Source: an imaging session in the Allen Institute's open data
# A slow walk rivals a new picture in primary visual cortex, and the mouse is not fooled

There is a simple way for a brain to notice that a scene has changed. Neurons respond less to what they have just seen, so anything new produces a larger response, and a downstream circuit need only wait for activity to cross a threshold.

In the mouse described here, a fixed threshold would have served poorly. The animal was mostly stationary, but when it took a few slow steps, excitatory cells in its primary visual cortex answered an old picture about as strongly as they answered a new one at rest. The mouse did not mistake those surges for changes. Yet it was regularly fooled by a surge that was no larger, the one that followed a skipped flash. Two things set a new picture apart from a few steps: which cells carried the activity, and how abruptly it rose.

## The circuit and the task

Primary visual cortex (V1) receives the eye's signals through the thalamus. It exchanges dense connections with its neighbour, the lateromedial area (LM). Excitatory neurons carry the output of both areas, and their responsiveness depends on recent stimulation, local inhibition and neuromodulators that track the animal's state.

This Allen Institute session followed 523 excitatory cells in one six-month-old male mouse, using the calcium indicator GCaMP6f at about 11 frames per second. V1 contributed 176 cells at 275 µm below the surface and 114 at 340 µm, called deep V1 here. LM contributed 148 cells at 175 µm, called superficial LM, and 85 at 275 µm. The deep V1 cells were the largest and may belong to upper layer 5, though no histology confirms this.

For an hour, one of eight natural pictures flashed for 250 ms every 750 ms, with grey in between. The mouse earned water by licking when the picture changed. About 3% of flashes were skipped, never just before a change. This was its third session with these pictures, so "new" below means only different from the preceding flash.

The mouse caught 107 of 122 changes, with a median reaction time of 347 ms. It was also impatient, and licked at 23% of repeats, counting only those at which it was not already licking. Each premature lick postponed the next change, so a picture typically stayed for about 30 flashes and once for 129. That accident gave the cortex unusually long stretches of identical input, against which its internal state stands out.

The cells were selective and sparse. Overall 59% reliably preferred some picture, from 44% in superficial LM to 81% in deep V1. Only about 1 to 2% produced a detectable calcium event on a given repeat at rest. Unless stated otherwise, a response means the summed size of such events 30 to 330 ms after flash onset. The usual reference is a settled repeat, ten or more flashes after a change. Ranges in brackets and error bars are 95% confidence intervals within this session.

## Movement sets the gain

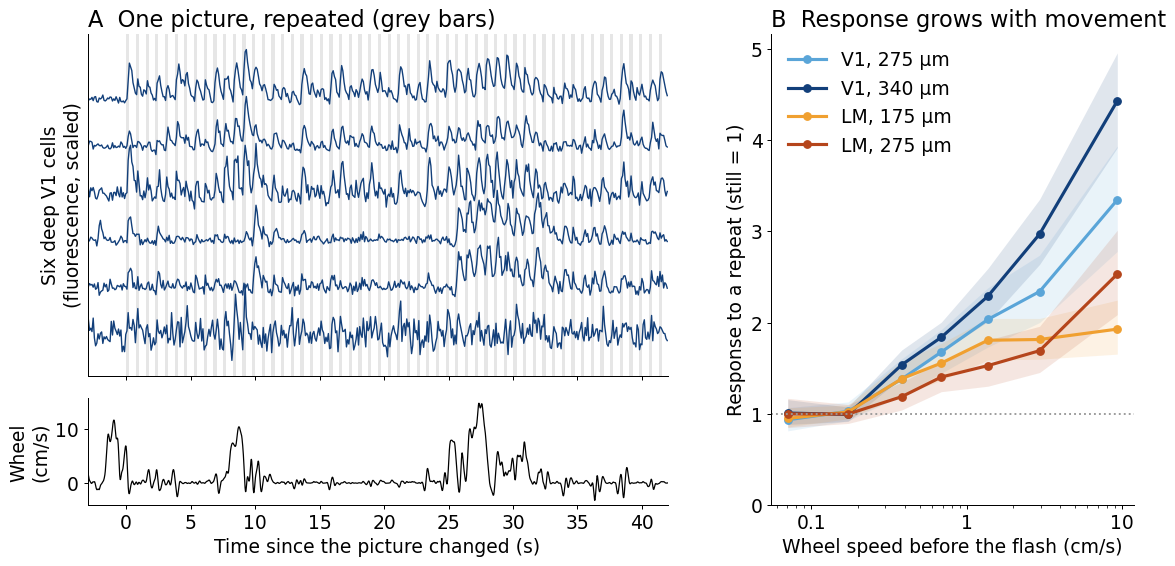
**1. Very little movement accompanies a large amplification in V1.** Before 41% of flashes the mouse was still, with its running wheel moving at less than 0.3 cm/s. Before 45% it was fidgeting, rocking the wheel at up to 2 cm/s, about half the time just after a lick. Before the remaining 14% it moved faster, usually walking forward at a few centimetres per second.

Fidgeting alone, at a median of 0.7 cm/s, raised the deep V1 response 1.9-fold. Walking raised it 3.5-fold (3.1 to 4.0). The walking gain was 2.7 in V1 at 275 µm, 2.0 in LM at the same depth and 1.9 in superficial LM. The planes also differed in how they followed speed. Deep V1 kept climbing, to 4.4-fold at about 9 cm/s, whereas superficial LM levelled off by about 1.4 cm/s.

Movement significantly enhanced 72% of deep V1 cells, 37% of the shallower V1 cells, 28% of the deeper LM cells and 17% of superficial LM cells. It suppressed only 13 cells in all. In deep V1 it acted as a multiplier, scaling activity 3.3-fold for a cell's preferred picture and 3.1-fold for the others. A selective cell answered 13% of its preferred flashes at rest and 30% during walking. Events in the deep V1 population identified the picture on 66% of held-out flashes at rest and on 95% during walking. Fluorescence, which retains weaker signals, did so on 83% and 97%.

The gain did not come from slow drift, since it appeared in 49 of the 52 runs of a single picture that contained both states. It survived removing flashes with licks, displaced gaze or large brain motion. Its exact size depends on the measure, because event detection misses small signals. In picture-specific fluorescence, which needs no threshold and cancels the shared glow of surrounding tissue, the deep V1 gain was 1.7 to 2.4.

**2. The gain follows a fast state that the pupil reports late.** Deep V1 responses were best correlated with wheel movement at the moment of the flash (rank correlation 0.56), but with pupil size one second afterwards (0.45). When the mouse was still, a wide pupil brought no benefit: responses with the widest pupils were 0.84 times those with the narrowest. In contrast, flashes followed by the strongest dilation evoked twice the response of those followed by the least. These cells seem to be most responsive as arousal is rising, before the pupil shows it.

Other work suggests a mechanism. Noradrenergic and cholinergic axons in cortex become active about one second and half a second, respectively, before the pupil widens (Reimer and colleagues, 2016). Stimulating cholinergic axons enhances responses in layer 5 but not in layer 2/3 (Yogesh and Keller, 2024). Brief neuromodulatory bursts accompanying each small movement would therefore fit both the timing and the depth seen here. That remains a guess, as no transmitter was measured. The ranking of planes was also not fixed. During a film shown after the task, when the mouse ran much faster, deep V1 (2.4-fold) fell behind the shallower V1 plane (3.4-fold), and superficial LM was not reliably amplified.

## Telling a new picture from a few steps

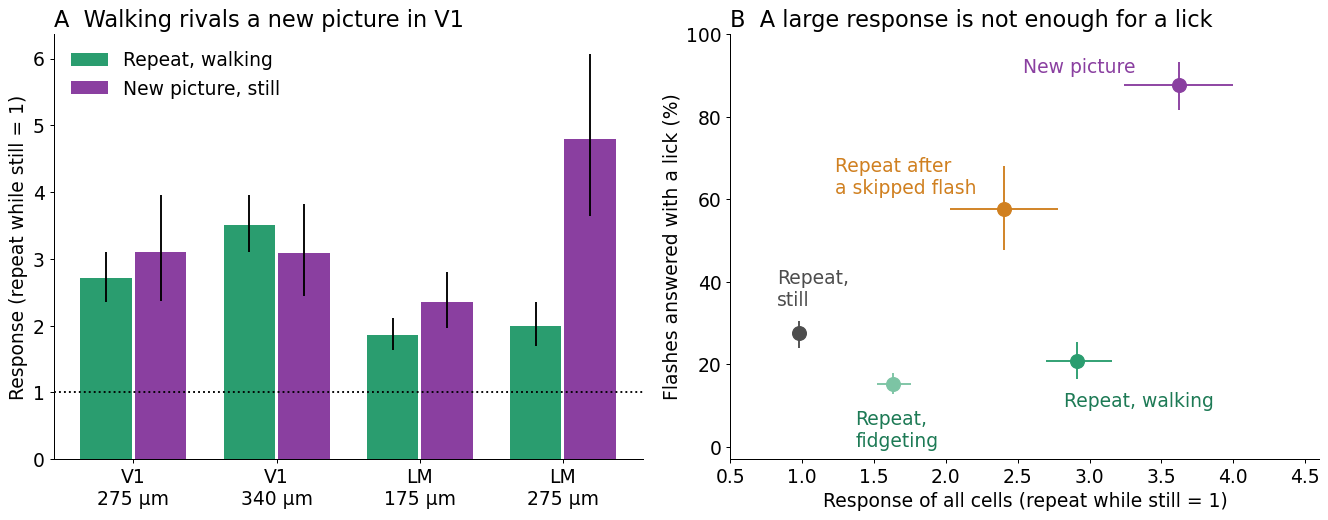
**3. In V1 the two surges are similar in size, but differ in pattern and abruptness.** With the mouse still, a new picture evoked 3.1 times the response to a settled repeat in both V1 planes. That is about what walking did. The deeper LM plane favoured change, with a factor of 4.8 against 2.0 for walking. Superficial LM was the least affected by change, at 2.4. Only 8% of its cells were individually enhanced, against 41 to 60% in the other planes.

Consider an observer handed one change seen at rest and one repeat seen while walking, who picks whichever evoked more total activity across both areas in the first 250 ms. That observer would be right 53% of the time (44 to 62%), no better than a coin. An observer who had learned from other trials how much to trust each cell would be right 84% of the time (78 to 89%), or 70% with V1 alone. Among selective deep V1 cells, a cell's enhancement by change was largely unrelated to its enhancement by walking (rank correlation −0.08).

Timing offered a second cue. The gain from movement outlasted a single flash, so a walking repeat usually followed a response that was already large. An observer who simply compared total activity with that on the preceding flash would be right 73% of the time (64 to 82%).

The near-equality in V1 also held in picture-specific fluorescence. Two things were less tidy. The overall fluorescence of V1 cells favoured change, 3.3-fold against 1.9-fold, as did the diffuse signal from surrounding axons and dendrites that mixes into it. And the deeper LM plane lost its preference for change in picture-specific fluorescence, so its role as a specialised change detector is uncertain.

A plausible explanation for the different patterns is that the two effects act at different sites. Adaptation would weaken the particular inputs that a picture has just used, while movement would raise the responsiveness of the receiving cells. Cells that differ in their susceptibility to each would give a downstream circuit the means to separate them.

**4. The mouse ignores the surge from walking and falls for one that is no larger.** Walking nearly tripled the response of the whole recorded population. Yet the mouse licked at 21% of repeats while walking and 28% while still. Walking did not simply prevent licking, since the mouse caught 22 of 26 changes while walking and 54 of 60 while still.

A skipped flash had a very different effect. The gap itself drew no extra licks (16%). When the same picture returned, the mouse licked on 49 of 85 occasions (58%), with the same median delay as for a real change. The cortical response to that returning picture was 1.5 to 2.0 times that to an average settled repeat. Summed over all cells it was 17% (4 to 30%) below the response to a repeat during walking, though that shortfall came from V1 alone and vanished in fluorescence.

Licking after a skipped flash is a known error in this task, and a model based on depressing synapses reproduces it (Hu and colleagues, 2021). In the model, synapses recover during the longer pause, so the old picture arrives looking partly new. This session fits that account, provided that whatever reads the cortex discounts the gain due to movement.

Either cue could help. The observer who weighted individual cells, though never trained on skipped flashes, rated the returning picture as more change-like than a walking repeat in 62% of pairs (56 to 68%), mainly thanks to LM. And compared with the last picture shown, total activity rose 1.1-fold for a walking repeat, 1.4-fold after a skip and 1.9-fold for a change, the same order as the licks. Abruptness is unlikely to be the whole answer, since the start of a walk brought a 1.3-fold rise and licks on only 25% of flashes.

These cells did not, however, explain individual decisions. Their pattern barely distinguished ordinary repeats that drew a lick from those that did not (54%, where chance is 50%). The rebound after a skipped flash was as large when the mouse held back as when it licked. Even the 15 missed changes evoked 1.8 to 2.7 times the repeat response. Most of the impulsive licks probably originated outside the recorded populations.

## What half a minute of repetition does

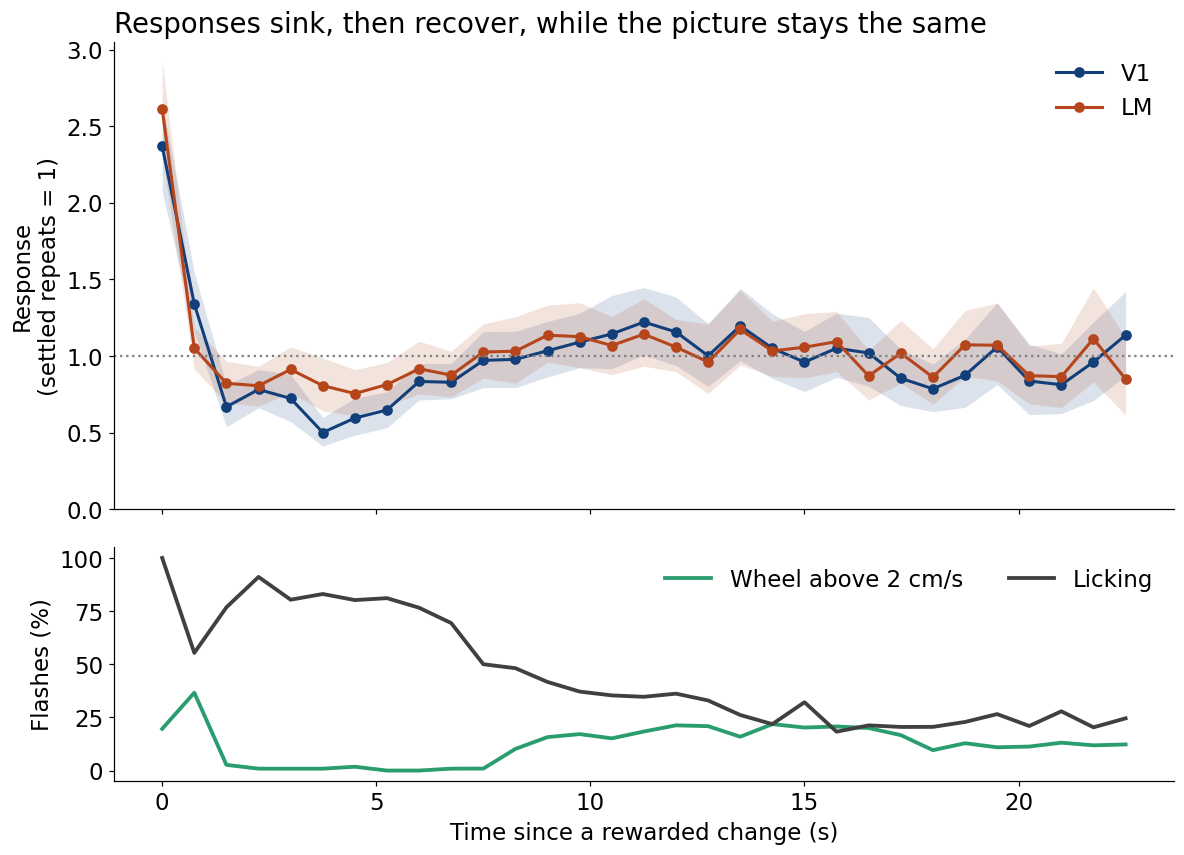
**5. The surge from a rewarded change is gone within two repeats, and V1 then dips and recovers.** The V1 response fell from 2.4 times its settled level to 1.3 on the next flash and 0.7 on the one after. It reached a low of 0.5 at about four seconds. Then it rose again, although the picture had not changed. Responses 3 to 5 seconds after the change were only 55% (48 to 64%) of those at 9 to 14 seconds. The dip was shallower in LM, at 74% and 82% in the two planes.

After that, repetition cost almost nothing. Beyond the fiftieth repeat, V1 responded at 95% (80 to 114%) of its level around the fifteenth. The response to the next change showed no reliable dependence on how long the previous picture had lasted, or on how similarly the two pictures drove the population. By these measures the circuit remembers the last few flashes, and accumulates little over the following half-minute.

The dip coincided with drinking. The mouse walked before 1% of flashes during the dip and 18% during the recovery. When only still moments were compared, the ratio rose from 55% to 88% (72 to 108%). Part of what looks like deepening adaptation is therefore probably the withdrawal of movement-related gain while the animal drinks. This is not the whole story. Wheel speed alone predicted a ratio of only 84%. A weaker dip (68%, range 48 to 96%) also followed the few missed changes, when no water came, though not reliably in fluorescence. A slowly fading inhibition triggered by the change could contribute. Either way, a session with changes every few seconds might show mainly the trough, and overstate how much these cells adapt.

## The cortex between flashes

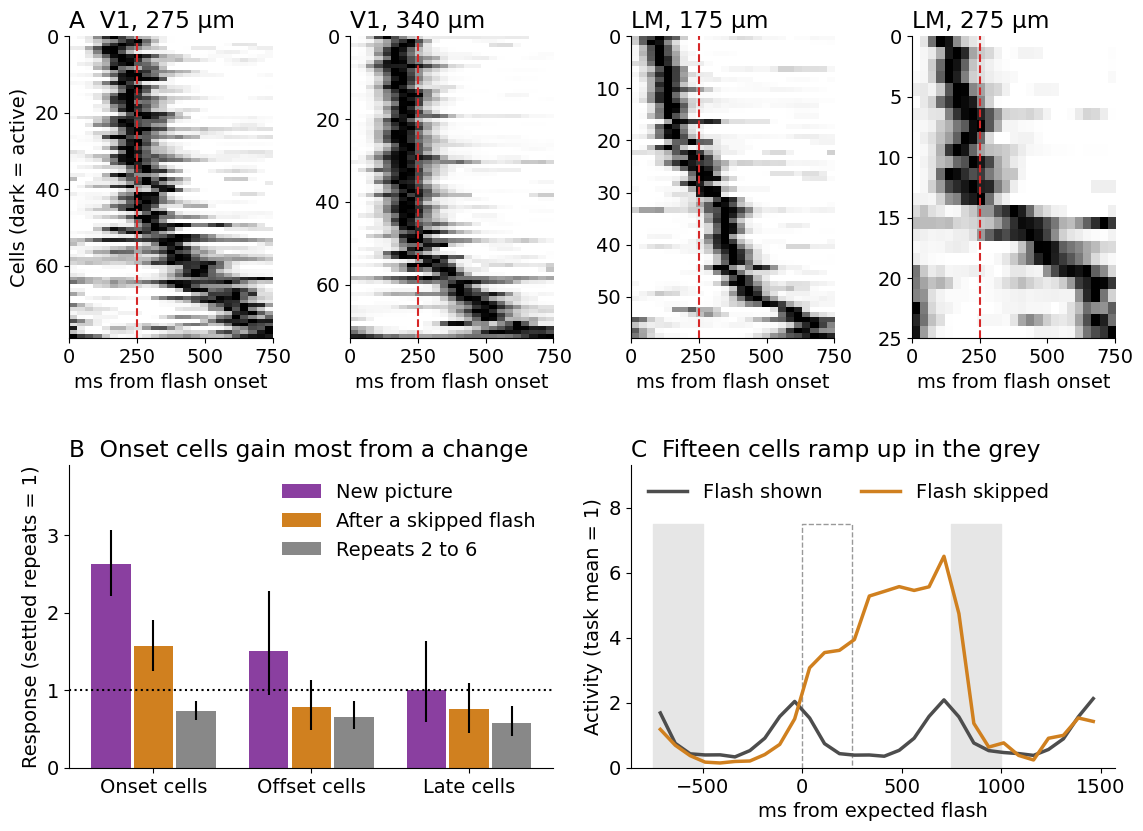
**6. Cells fire in a repeatable order, and the early ones carry most of the signal of change.** Among 235 selective cells with a reproducible time course, 143 peaked within 300 ms of flash onset. Another 46 peaked just after the picture vanished, and 46 later in the grey. The upper panels order cells by one half of the trials and show the other half, with a dashed line where the picture ends. Thus 39% of these cells were most active when there was no picture on the screen.

Deep V1 fired mostly as a single volley, peaking near 210 ms. Superficial LM had a brisk onset group peaking near 140 ms and a distinct offset group about a quarter of a second later. It is surprising that the higher area peaked first, but this does not show that it is driven first. Its lead over deep V1 at half-rise was only 18 ms, which is within the uncertainty of the scan, and its calcium signals also decayed faster. The safer reading is that superficial LM marks the beginning and end of a picture with brief responses, while V1 builds for longer.

Onset cells carried the classic signs of adaptation. They responded 2.6 times as strongly to a new picture as to a settled repeat, and 1.6 times as strongly after a skipped flash. Offset cells gained less certainly from a new picture, 1.5-fold (0.9 to 2.3), and nothing from a pause. Late cells gained from neither. Their activity was 1.0 times its usual level (0.6 to 1.6) after a new picture, and 0.75 times (0.45 to 1.09) after the flash that followed a skip. All three groups shared the dip over the second to sixth repeats, falling to 0.6 or 0.7 of their settled level.

Activity in the last 300 ms of the grey still identified the preceding picture on 49% of held-out flashes, against a chance level of 12.5%. By the end of a skipped flash's interval this had faded to 20%. The cortex therefore holds a brief active trace of the picture, though lingering calcium may inflate it. One guess is that onset cells depend on inputs that weaken with use, while late cells rebound from inhibition that adapts less.

**7. The few cells that respond to a skipped flash look like cells released from suppression.** Onset and offset cells were essentially silent when their preferred picture was skipped, at a few percent of their usual response. They did not replay the expected image. Only 15 of the 523 cells, 10 of them in LM, were significantly more active during a skipped flash than during a real one.

As a group, these cells were already ramping up towards the end of every ordinary grey interval, and each flash cut them off. When no flash came, the ramp carried on until the next picture ended it. They were also about twice as active during minutes of plain grey screen as during the task, whereas the typical other cell was 0.6 times as active. No flash was due in those minutes, so no expectation could have been violated. A skip drove them harder still, to about five times their task average. Release from picture-driven inhibition, with a brief rebound, could explain this without a prediction error, though it does not rule one out. Electrical recordings in the same task likewise found that visual cortical firing ramps through omissions without interruption (Nitzan and Buzsáki, 2025).

## What this adds up to

That locomotion raises gain in V1 and improves coding is well established (for example, Christensen and Pillow, 2022), as is adaptation to repeated pictures. This session shows how the two compare in the same cells of a nearly stationary animal. With movements slower than a centimetre per second, deep V1 responses were about two thirds larger, and a slow walk rivalled the V1 response to the very event the mouse was rewarded for detecting. Its behaviour followed stimulus history and largely disregarded the gain.

How it did so is open. A downstream circuit could weight cells by their sensitivity to change, compare each flash with the one before, or raise its threshold using a copy of the movement signal. The first two would work on these cells, but nothing here shows that the brain uses either. These are correlations in one mouse, in which movement cannot be separated from arousal. There was one field of view per area and depth, and five cells carried 59% of the superficial LM response, so differences between planes may partly reflect which cells, and which parts of the pictures, each field sampled.

